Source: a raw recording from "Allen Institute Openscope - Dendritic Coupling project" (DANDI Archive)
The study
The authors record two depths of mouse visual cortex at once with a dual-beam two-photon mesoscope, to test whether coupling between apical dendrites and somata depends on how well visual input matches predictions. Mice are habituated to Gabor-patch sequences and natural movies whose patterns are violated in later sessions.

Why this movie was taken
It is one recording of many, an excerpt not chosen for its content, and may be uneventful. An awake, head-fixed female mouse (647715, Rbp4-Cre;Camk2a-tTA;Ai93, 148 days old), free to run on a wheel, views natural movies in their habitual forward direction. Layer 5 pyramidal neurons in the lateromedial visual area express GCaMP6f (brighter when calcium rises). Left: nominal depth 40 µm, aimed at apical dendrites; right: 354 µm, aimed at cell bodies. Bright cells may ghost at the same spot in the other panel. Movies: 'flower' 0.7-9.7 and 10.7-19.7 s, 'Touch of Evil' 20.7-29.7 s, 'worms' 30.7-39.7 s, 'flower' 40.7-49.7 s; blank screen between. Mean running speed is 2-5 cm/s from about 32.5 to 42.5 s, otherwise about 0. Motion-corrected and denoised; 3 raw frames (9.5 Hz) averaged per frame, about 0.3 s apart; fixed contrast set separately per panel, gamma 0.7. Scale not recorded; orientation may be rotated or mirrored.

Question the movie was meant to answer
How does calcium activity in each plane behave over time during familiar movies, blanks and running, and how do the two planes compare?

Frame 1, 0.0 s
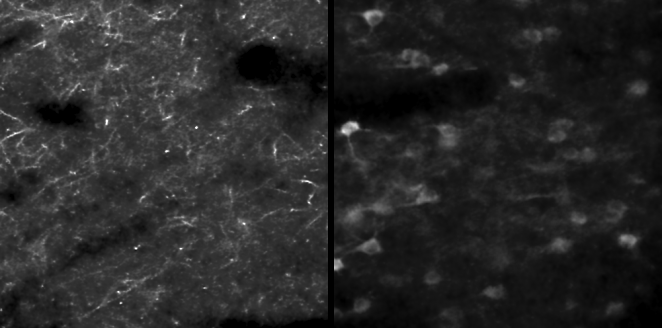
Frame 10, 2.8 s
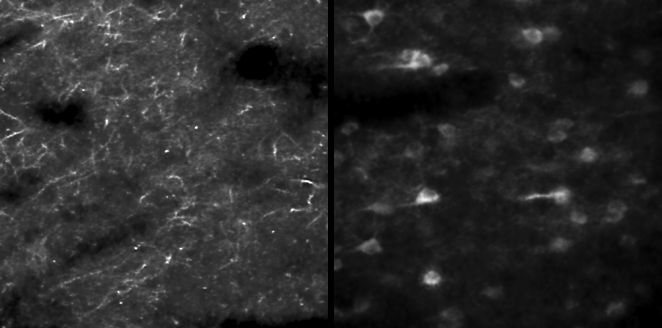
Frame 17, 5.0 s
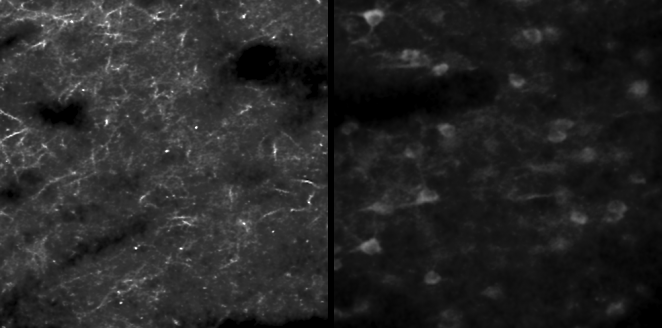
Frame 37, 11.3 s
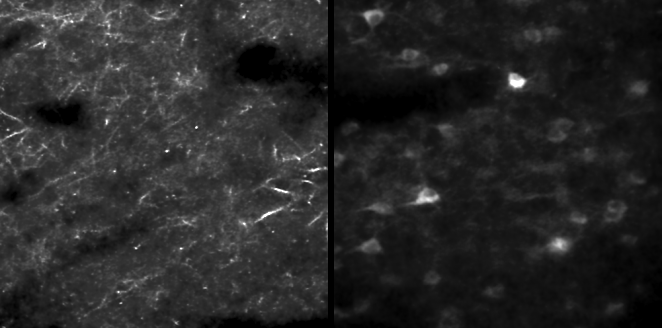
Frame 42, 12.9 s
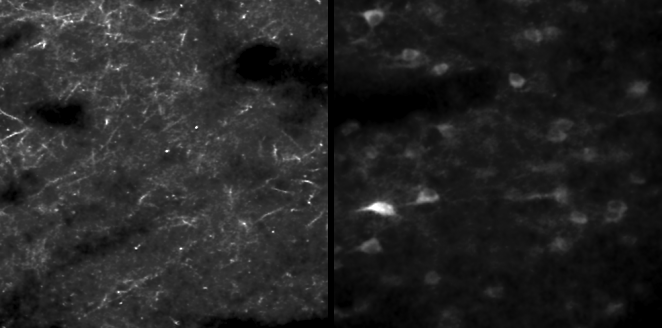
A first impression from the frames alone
One somatic ensemble lights at the same phase of the 10 s movie/blank cycle three times, possibly a 'flower' offset response. Seen: the soma below the vessel lights with the blurred cell and diffuse patch at 0.0, 20.2 and 50.1 s; the edge soma joins clearly in the first two. The last two times fall about 0.4-0.5 s after 'flower' ends. Inference: if the 10 s cadence held before the excerpt, a movie ended at about -0.3 s, so the opening activity would also follow an offset. Known: visual cortex has offset responses. Against a simple offset response, the soma below the vessel did not fire strongly after the first 'flower', and the full group did not fire after 'Touch of Evil' or 'worms'. Both clear cases ended a block of 'flower', and the failure came before an immediate repeat. Movie-specific offset, sequence context or a spontaneous ensemble could explain this.

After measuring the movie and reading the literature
Same few neurons often fire when clips end
In one mouse, three neighbouring signals in the visual cortex, one of them a clear neuron, lit up together at 5 of 10 moments when a film clip had just given way to a blank screen, over two days eight days apart and after more than one film, which looks like a response to clips ending but rests on few moments and one animal.

What is seen. In the deep plane, one soma below the large vessel is quiet except for four large transients, at 0.3, 6.0, 20.5 and 50.1 s. The last two half-rise 0.25 and 0.23 s after 'flower' ends; the first fits an offset inferred from the 10 s cadence. A blurred neighbour, a diffuse patch and a further faint region join all three. The edge soma joins two. The resulting patterns are among the most alike of all distant frame pairs (r 0.64-0.78; 99th percentile 0.48), because of these few cells. Specificity varies: the blurred cell fires often elsewhere and rises before the last offset.

Does it repeat? The same field was filmed eight days earlier and registers well (local r 0.77-0.84; other mice, whole-field, 0.17-0.19). There, the soma's matched position peaks only at 0.0, 10.6 and 20.4 s. The blurred cell and faint region join at the first two, following an inferred offset and a 'worms' offset; nothing follows 'Touch of Evil'. Over both days the three signals respond together at 5 of 10 offsets, 3 of 8 if only known offsets count: 'flower' 2 of 3, 'worms' 1 of 3, 'Touch of Evil' 0 of 2. Under Gabors the co-activation is absent. Two other mice show no such group.

What went against it. Half the offsets failed. The soma also fired once mid-movie and twice under Gabors. Overlap of repeated-offset cells across days was not significant (1 of 14 matched, p=0.14), although their offset counts correlate (r=0.73, p=0.04). The diffuse patch does not join on the earlier day. Some best phases lie slightly before the offset, which frame averaging could partly explain; averaging could not make cell-shaped co-activation at matching places. The excerpt cuts off the first event's start and the last event's peak.

Reading. An unreliable offset response of a few layer 5 cells in this mouse is the best explanation (about 60%). The 'flower'-specific version fails, because 'worms' can evoke it. Shown: co-activation, timing, and repetition at matching positions. Inferred: cell identity and two offsets. Untested: cause, arousal or eye movements, and movie selectivity; these need the full session with pupil data.

Known? No paper on this dandiset was found. The nearest one opened, PMC10192216, reports average offset transients in the same layer 5 line with other stimuli; lasting visual-cortex ensembles are also published (PMC8376248). What is left is a small new case of a known kind.

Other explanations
1. Spontaneous ensemble landing on offsets by chance (about 15%). For: post hoc choice of cells, 5 of 10 failures, A's 6.0 s event, overlap p=0.14. Against: the earlier day's 2 of 2 known A events (p=0.006) and the joint response there.

2. Response to closing movie frames or anticipation of the end (about 12% as the main driver; more plausible for B). For: B's early rise and early best phases for B, and for H on the earlier day; 'flower' evokes movie-locked patterns at other times (best lag is the matched phase in all three 'flower' pairs). Against: A half-rises 0.23-0.25 s after the end, and A responds after two different movies.

3. Arousal, pupil or eye-movement change at blanking rather than a visual offset signal (about 10%). Untested: no pupil data here. For: failures from trial to trial; the near-failure after 'worms' in the main movie came during running. Against: running was about 0 at the other main-movie offsets, both with and without a response.

4. Sequence context, only after the last of a block (about 2%). Against: the earlier day's stronger known response preceded a repeat of 'worms', and the weaker a change.

5. Imaging artefact (about 1%). Averaging (3 raw frames plus denoising in the main movie; 2 frames plus a 3-frame running mean earlier) can smear onset by a few tenths of a second and may explain some pre-offset rises, but cannot create cell-shaped co-activation at matching positions. The superficial panel at A's spot correlates 0.56 with A, which could be ghosting; A itself is a clear deep soma with processes. Screen-light leak would not give isolated cells. Excerpting hides the onset of the first event and the peak of the last.

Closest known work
Nearest: PMC10192216 (passages opened). Same: OpenScope programme, Rbp4-Cre;Camk2a-tTA;Ai93 layer 5 line (and a layer 2/3 line), somata and dendrites, transients aligned to stimulus offset. Differs: Gabor and visual-flow stimuli, responses averaged over ROIs. Left as new: natural-movie offsets and a few signals at matching positions co-active after 5 of 10 offsets over two days in one mouse.

PMC8376248 (passages opened): visual-cortex layer 2/3 ensembles, spontaneous or evoked, can last up to 46 days. Differs in layer and stimulus; no offset group in the passages read.

PMC8397750 (passages opened): natural-movie response episodes in V1 stable in time but unstable in gain across weeks, which resembles the unreliability here; no offset analysis in the passages read.

PMC8397766 (passages opened): drift of natural-movie responses, including movies split by gray screens; no offset group in the passages read.

PMC10619982 (passage opened): movie-fields; the one passage found concerns peak detection at movie ends.

PMC11787536 (abstract only): responses to omitted familiar images; a different event.

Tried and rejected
- 'Flower'-only offset response: rejected, since A, B and H respond after 'worms' at 9.8 s eight days earlier.
- A general offset population in every mouse: not supported. ROIs responding at 3 or more offsets, against the maximum over shifted phases: main 6 vs 5, earlier same-mouse day 3 vs 0, rec_15984394 1 vs 1, rec_15983545 0 vs 3.
- Overlap of repeated-offset ROIs across days: 1 of 14 matched in both sets, p=0.14, not significant; H fell outside the automatic matching and was placed by hand from the registration.
- Event-onset test on 71 ROIs: no cell reached 3 offset cycles, because a transient already under way at frame 1 is not counted.
- Mean-level phase test, earlier day: offset ranked 5th-6th of 100.
- D does not join on the earlier day (no peak; A-D correlation 0.19), C is outside that field, and F shows no peak there.
- 'Touch of Evil' ends recruit few ROIs (1, 0, 1, 1, 1 over four recordings): suggestive only.
- The single cell in rec_15984394 (x317, y35) rises before one offset and up to 0.9 s after another.
- Apical plane: patchy changes at 19.7, 39.7 and 49.7 s, not tied to these cells.

